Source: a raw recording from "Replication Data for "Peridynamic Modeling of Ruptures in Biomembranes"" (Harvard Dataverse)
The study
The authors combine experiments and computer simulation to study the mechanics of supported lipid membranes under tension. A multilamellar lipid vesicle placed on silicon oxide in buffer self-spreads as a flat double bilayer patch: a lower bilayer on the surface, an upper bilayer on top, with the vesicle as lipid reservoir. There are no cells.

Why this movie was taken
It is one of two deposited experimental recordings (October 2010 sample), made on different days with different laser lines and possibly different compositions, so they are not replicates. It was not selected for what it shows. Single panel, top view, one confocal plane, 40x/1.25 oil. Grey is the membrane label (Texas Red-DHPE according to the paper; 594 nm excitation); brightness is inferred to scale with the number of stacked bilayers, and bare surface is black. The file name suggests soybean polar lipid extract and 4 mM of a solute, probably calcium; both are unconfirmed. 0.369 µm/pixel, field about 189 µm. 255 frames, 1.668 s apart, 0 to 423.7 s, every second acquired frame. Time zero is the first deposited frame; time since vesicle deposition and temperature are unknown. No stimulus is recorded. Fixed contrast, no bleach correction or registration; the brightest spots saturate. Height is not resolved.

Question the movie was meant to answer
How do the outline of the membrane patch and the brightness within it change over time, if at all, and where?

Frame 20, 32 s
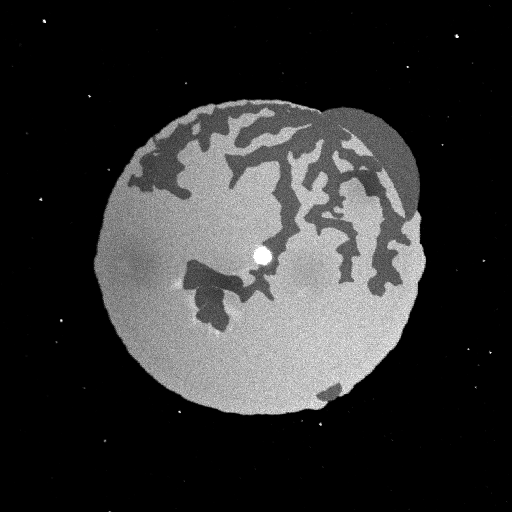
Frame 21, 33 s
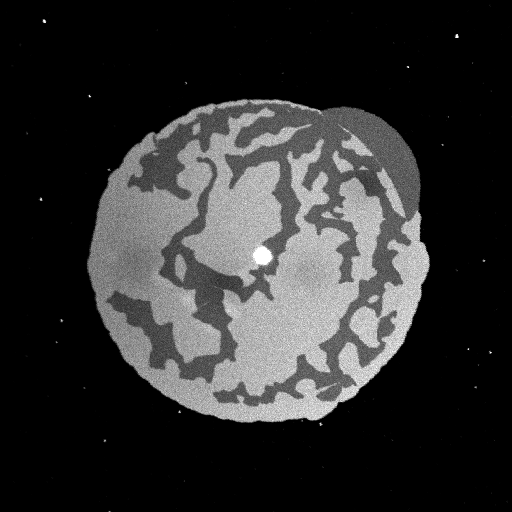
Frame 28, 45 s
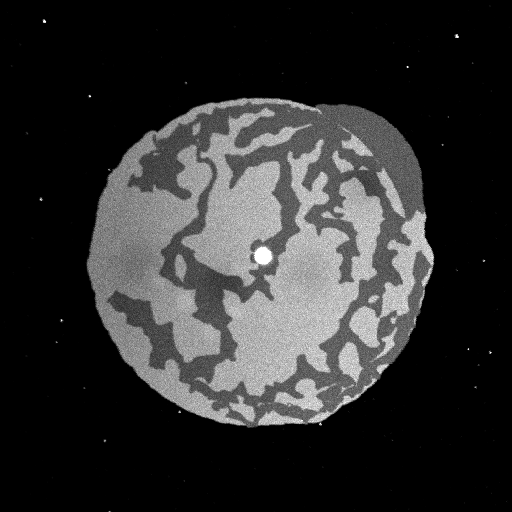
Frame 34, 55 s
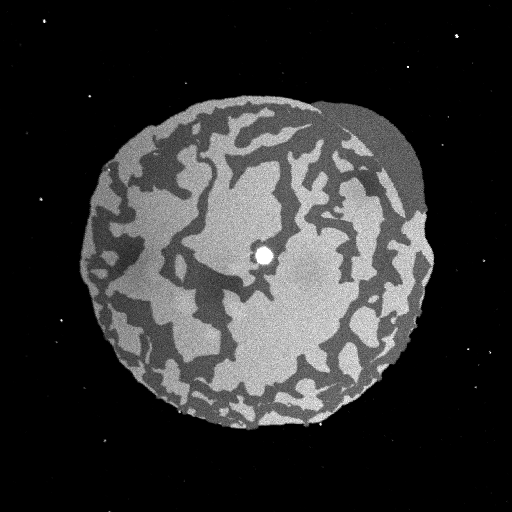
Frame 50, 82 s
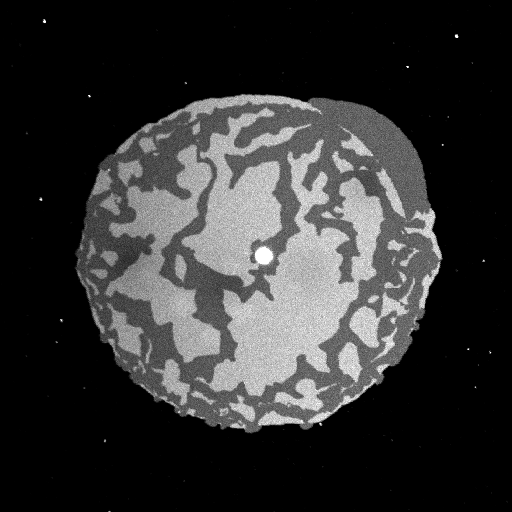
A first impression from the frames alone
Rupture mode changes with time: early tears are broad and smooth, late tears in the same zone are perforated. Frames at 32-33 s show wide open branches with few remnants. The 335-357 s tear between those same branches instead leaves thin hooked strips and a row of small pores, and a right-margin sliver also opens as tiny pores at 195-197 s. Because the late island tear lies in the same inner region as early branches, position alone does not easily explain the change. Inference: pinning contacts between the bilayers multiply or strengthen over minutes, or lower tension makes pores stop between contacts. Ageing of inter-bilayer adhesion is not in the background.

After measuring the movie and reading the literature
Late membrane tears leave more strips; cause unclear
In one artificial membrane patch, three late tears left more thin strips of membrane behind than the first big rupture, but strips and small holes were already forming within about 40 seconds of that rupture, so there was no clean switch in how the membrane breaks, and the movie cannot say whether age, tension, tear size or position is responsible.

First what counts against the finding. There is no clean switch from smooth to perforated tears. The first rupture already leaves strips one or two pixels wide beside the older single-bilayer lobe. Slivers and a small hole form at 43 s, and hooked strips like the late ones at 68-70 s. Tears at 127 and 212 s leave few remnants (ratio 0.07 and 0.17); those at 212 and 322 s are compact lobes. The 197 s pores cover about 4 um2, on a triangle frayed since 70 s.

A quantitative difference is nevertheless there. The first rupture removes 2412 and 1274 um2 in consecutive frames and leaves branches 4.4 and 3.7 um wide. Five minutes later the island between the branches tears again, in pieces of 25, 58 and 21 um2, leaving hooked strips and two holes joined by a neck. Counting each burst once, the ratio of new thin remnants to torn area is 0.43, 0.66 and 0.41 in 3 of 3 bursts after 320 s, above 9 of 9 earlier bursts, the highest being 0.37 at 68-70 s. The trend with time (rho 0.64, P=0.024) is not monotone and depends on how a strip is defined; given tear area it disappears with a stricter cut. Tear width follows torn area more than time.

I expected geometry to account for this: late tears are small and open beside older tears, so they cut off strips. In 5 of 5 bursts from 197 s on, 98-100% of strip pixels do lie within 3 um of an older tear. Two tests went against this as the full account. In the first burst, 83% of strip pixels lie far from any older edge. And windows matched for torn area and for closeness to an older tear still give late medians of 0.40, 0.62 and 0.27 against 0.10 in the first burst, although 68-70 s gives 0.33.

So the cause is open. Falling tension fits the slow late expansion but is not measured. Ageing of bilayer contacts is possible, but contacts are not seen. Position is confounded too: the same-zone comparison is three bursts against one. I favour tear size, geometry and tension together, at about 55%. This is one patch; the other movie, of the floral type, has threads from the start and tests nothing here.

The source paper, which I opened, reports fractal ruptures, calcium pinning and threads, but no early-late comparison in the parts read. Its cited avalanche study could not be opened. Triggered tears at fixed distance from an edge, at several ages, with and without chelation, would decide.

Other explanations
1) Pinning contacts multiply or strengthen with age (first reader), about 20%. For: remnant ratio rises with time (rho 0.64, 12 bursts), survives size and edge matching, and 3 of 3 late bursts exceed 9 of 9 earlier ones; buffer has 4 mM Ca2+. Against: not monotone (0.37 at 68-70 s, 0.07 at 127 s, 0.17 at 212 s); the 68-70 s matched median (0.33) exceeds the 355-357 s one (0.27); trend depends on the sliver cut. Contacts are not visible in this movie, so the test cannot be run here.
2) Lower tension alone, about 10%: the slow late expansion fits; not measured.
3) Fixed spatial differences in pinning, about 10%: all 3 late bursts lie 21-31 um from the vesicle, and the only earlier burst reaching there is the first, so the same-zone comparison is 3 bursts against 1.
4) Sampling or resolution loss of early strips, about 5%: visible strips persist.

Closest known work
PMC5102442 (opened, source paper): same system, fractal branches, threads read as pinning. Left as new: only a time comparison of remnants in one patch, with no cause shown. Gözen et al., 'Fractal avalanche ruptures in biological membranes' (its ref 1; no PMC id, not in the index; not opened): by title repeated ruptures in this preparation, may well already show this. PMC8219408 (not opened, abstract only): peptide-induced fractal rupture of an upper leaflet; different cause and layer.

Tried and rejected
First event map used an opening that lost fine tears. A remnant measure with hole filling enclosed the whole patch in the big event and was discarded. The old-edge tests in checks counted the bare outer rim as an old edge and were corrected; the fall of remnants with distance from an edge is therefore not used as evidence, and in the middle events it rested almost entirely on one burst. My earlier view that geometry and size are enough was tested with edge- and size-matched windows and came out against. Searches for ageing, pinning and calcium found no other double-bilayer study.

